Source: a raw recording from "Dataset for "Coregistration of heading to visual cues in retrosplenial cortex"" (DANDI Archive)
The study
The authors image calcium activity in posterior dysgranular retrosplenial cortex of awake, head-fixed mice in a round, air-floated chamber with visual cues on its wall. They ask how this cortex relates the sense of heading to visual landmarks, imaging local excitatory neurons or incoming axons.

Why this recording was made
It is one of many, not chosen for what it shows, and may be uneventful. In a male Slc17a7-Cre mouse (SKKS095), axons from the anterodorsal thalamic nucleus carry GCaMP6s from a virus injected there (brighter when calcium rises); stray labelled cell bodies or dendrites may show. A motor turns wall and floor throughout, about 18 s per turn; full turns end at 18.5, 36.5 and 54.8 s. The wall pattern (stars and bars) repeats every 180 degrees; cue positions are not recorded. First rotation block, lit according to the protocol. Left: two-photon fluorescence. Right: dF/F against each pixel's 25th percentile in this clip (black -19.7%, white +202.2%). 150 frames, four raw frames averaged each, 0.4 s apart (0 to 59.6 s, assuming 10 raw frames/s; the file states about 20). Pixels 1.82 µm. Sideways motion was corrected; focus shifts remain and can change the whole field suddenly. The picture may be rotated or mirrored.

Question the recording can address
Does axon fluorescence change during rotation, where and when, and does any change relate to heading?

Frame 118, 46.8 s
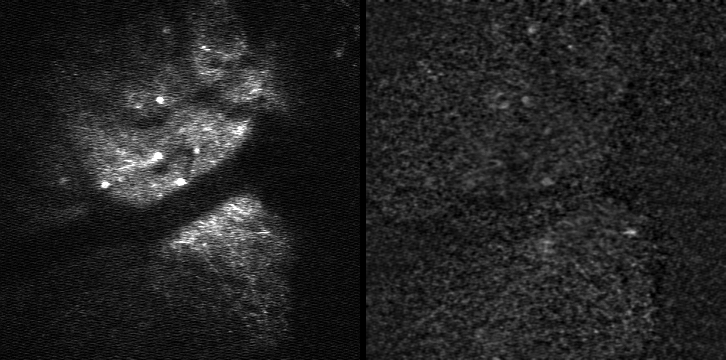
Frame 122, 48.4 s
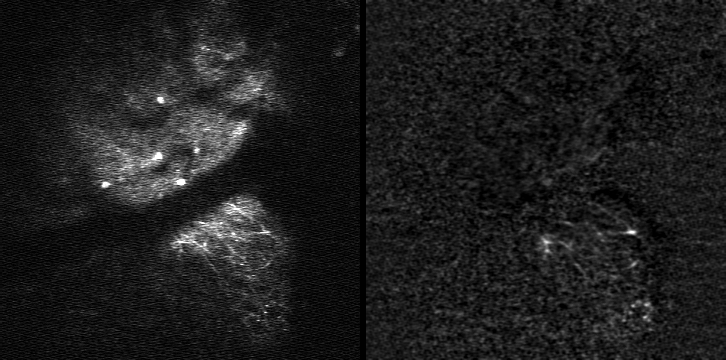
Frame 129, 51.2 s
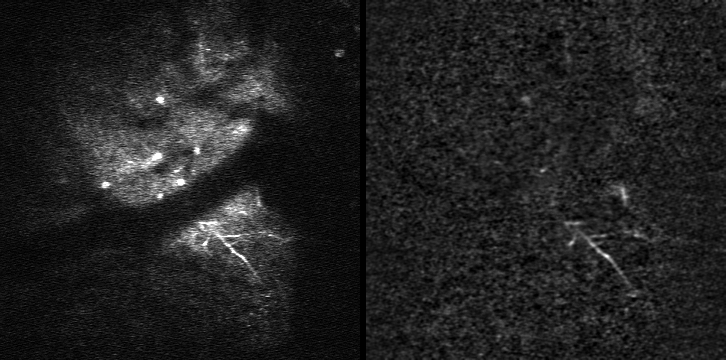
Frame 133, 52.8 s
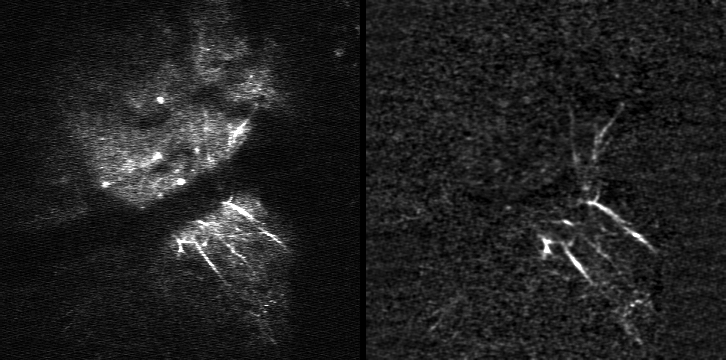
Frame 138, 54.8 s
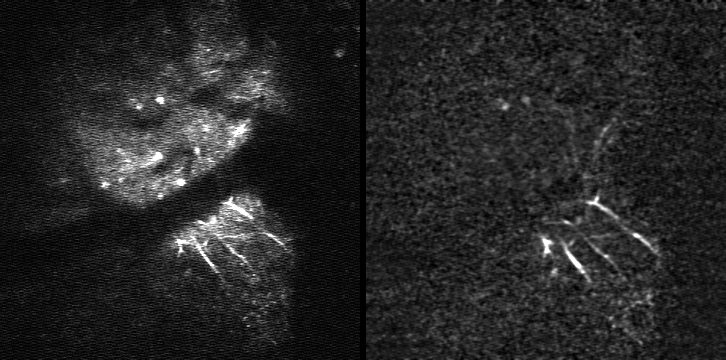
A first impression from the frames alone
One dendritic spot lights alone about 4 s before its arbor fires, then outlasts the arbor. Seen: a short segment brightens alone from about 43.2 s and is still raised at 45.6-46.8 s. The lower-field arbor fires at 47.2 s. The spot keeps the same place at 48.4 and 49.2 s as the arbor fades, is faint at 50.8 s, and lies within roughly 10 µm of the brightest point of the thick branch at 52.4-56.0 s. A spot there also shows at 11.6 s, after the same arbor's 10.4 s event. Known: dendrites can produce calcium events confined to one branch as well as tuft-wide ones. Inference: this may be a local dendritic event or hotspot in a branch that later joins global bursts. The notes treat it only as an edge process that may belong to the arbor. A tilted dendrite crossing the focal plane, or a separate cell's neurite, could mimic it.

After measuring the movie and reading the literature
Early spot is probably another cell's crossing fibre
A small spot brightens a few seconds before a large branching cell lights up, but three other patches 60 to 157 micrometres away begin at nearly the same moment while the branch beside the spot stays dark, so a different fibre crossing the same place is more likely than one branch acting alone, although one event without depth information cannot prove it.

What cannot be settled comes first: there is no depth information, and this is one event at one place. Whether the spot lies on the arbor's dendrite or on another fibre crossing it cannot be proven here.

The brightening is real. A short segment rises at 43.2 s by +1.38 dF/F, 13.8 baseline SD per frame, while registration, round-body brightness and image correlation are flat. The arbor's branches follow at 46.8-47.2 s, its node perhaps from 45.6 s.

It is not alone. Three patches, one 60 µm and two about 150-157 µm away, start in the same or next frame. All three step up more than any of 400 control regions (7.8-13.0 against at most 5.8), although they were picked because they lit. In three of three arbor events none of them exceeds the control 95th percentile. Conversely the thick branch is silent 21 µm from the spot at onset, though it reaches +1.55 later. The spot's ridge is flat where the branch slopes. I infer, at about 75%, that something outside the arbor crosses here.

Several measurements go against this or limit it. The link between spot and patches rests on one onset: outside the main event partial correlations are 0.33-0.36, between the control 95th and 99th percentiles. Later joint rises hold for 1, 0 and 2 of 3 patches. The spot stays raised at 50-52 s after the patches have faded, dips as the arbor rises at 47.2 s, and rises in the arbor's 10.4 s event. The remote seed-map peak is within the shifted-seed range. A local event on the arbor keeps about 15%.

Could processing have made it? I measured the fluorescence panel, so the percentile baseline of the change panel is not involved. Averaging four raw frames hides any order within 0.4 s, so "same time" means within a frame. Halved resolution and saturation (131 pixel-frames) blur a crossing and clip amplitude, but do not create a 7 s rise. The 60 s excerpt limits the number of events. If the true rate is 20 frames/s, all times halve.

Heading does not explain it (0.17 or less at the same headings earlier, 1.19 here), and the spot precedes only one of three arbor events.

In two other movies compact events also have remote partners above chance (20 of 23 and 31 of 35; null maxima 15 and 28), so shared onsets are ordinary.

The source passages I read do not describe this. PMC6974354, the nearest paper opened, finds branch-only events rare and warns that crossing processes mimic them; PMC6821494 finds that sustained local signals usually follow global events. Nothing new remains beyond one ambiguous example.

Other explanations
1) Local dendritic event on the arbor's thick branch: about 15%. For: position at the crossing; confined; points (c) and (e) above. Against: 3 of 3 synchronous patches outside the arbor; flat orientation; opened papers find branch-only events rare, mostly small or following global events. Not excluded without tracing.
2) Several unrelated fibres or cells starting together: about 7%; shared bouts are common in this clip, and the link between patches rests on one onset.
3) Focus shift or tilted process moving into plane: <3%; indices flat at onset.
4) Noise or line artefact: <1%; 13.8 SD per frame for six frames.
5) Heading response: not supported; same headings (28-162 degrees) in two earlier turns gave 0.03 and 0.17, half a turn earlier -0.05, against 1.19 here.
6) Spot predicts the arbor: 1 of 3 arbor events; the 10.4 s event had no spot rise before it (-0.05 and 0.09 at 8.8 and 9.2 s), and at 52.4 s the spot was declining.

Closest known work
Nearest: PMC6974354 (opened; Francioni 2019). Same: branch-specific versus tuft-wide calcium in awake mice; <3% of transients branch-specific and mostly small; it warns that axons or dendrites of other cells can mimic local dendritic signals, the explanation preferred here. Differs: V1, sparse reconstructed neurons, red motion marker. Left as new: nothing beyond one unresolved example in another area.
PMC6821494 (opened; Kerlin 2019): most dendritic transients are global; independent activity often is sustained elevation AFTER a global event, up to seconds. Here the spot comes before; motor cortex.
PMC10082791 (opened): source; axon ROIs by heading tuning.
PMC11893454 (abstract only): retrosplenial branch-specific plasticity in memory linking; different question.
Voigts and Harnett 2020 (cited by the source) was not found by search, so not checked.

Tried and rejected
Focus or shift: flat at onset. Spot alone: rejected, 3 companions. Spot as part of a thick-branch event extending outward: branch silent nearby. Heading locking: rejected. My own earlier claim that spot and patches re-rise together at 48.4, 55.2 and 58.0 s: tested and withdrawn for 55.2 s, narrowed for the others. Search for more of the cell across the field: not decisive (seed map 0.76 versus null up to 0.81; step scores in other windows reach 23.7 because other cells fire). Dots at (270,302): partial r 0.04, not included. First survey too permissive (133 compact events in the main clip), replaced by a check and given a shifted-time null in a check.

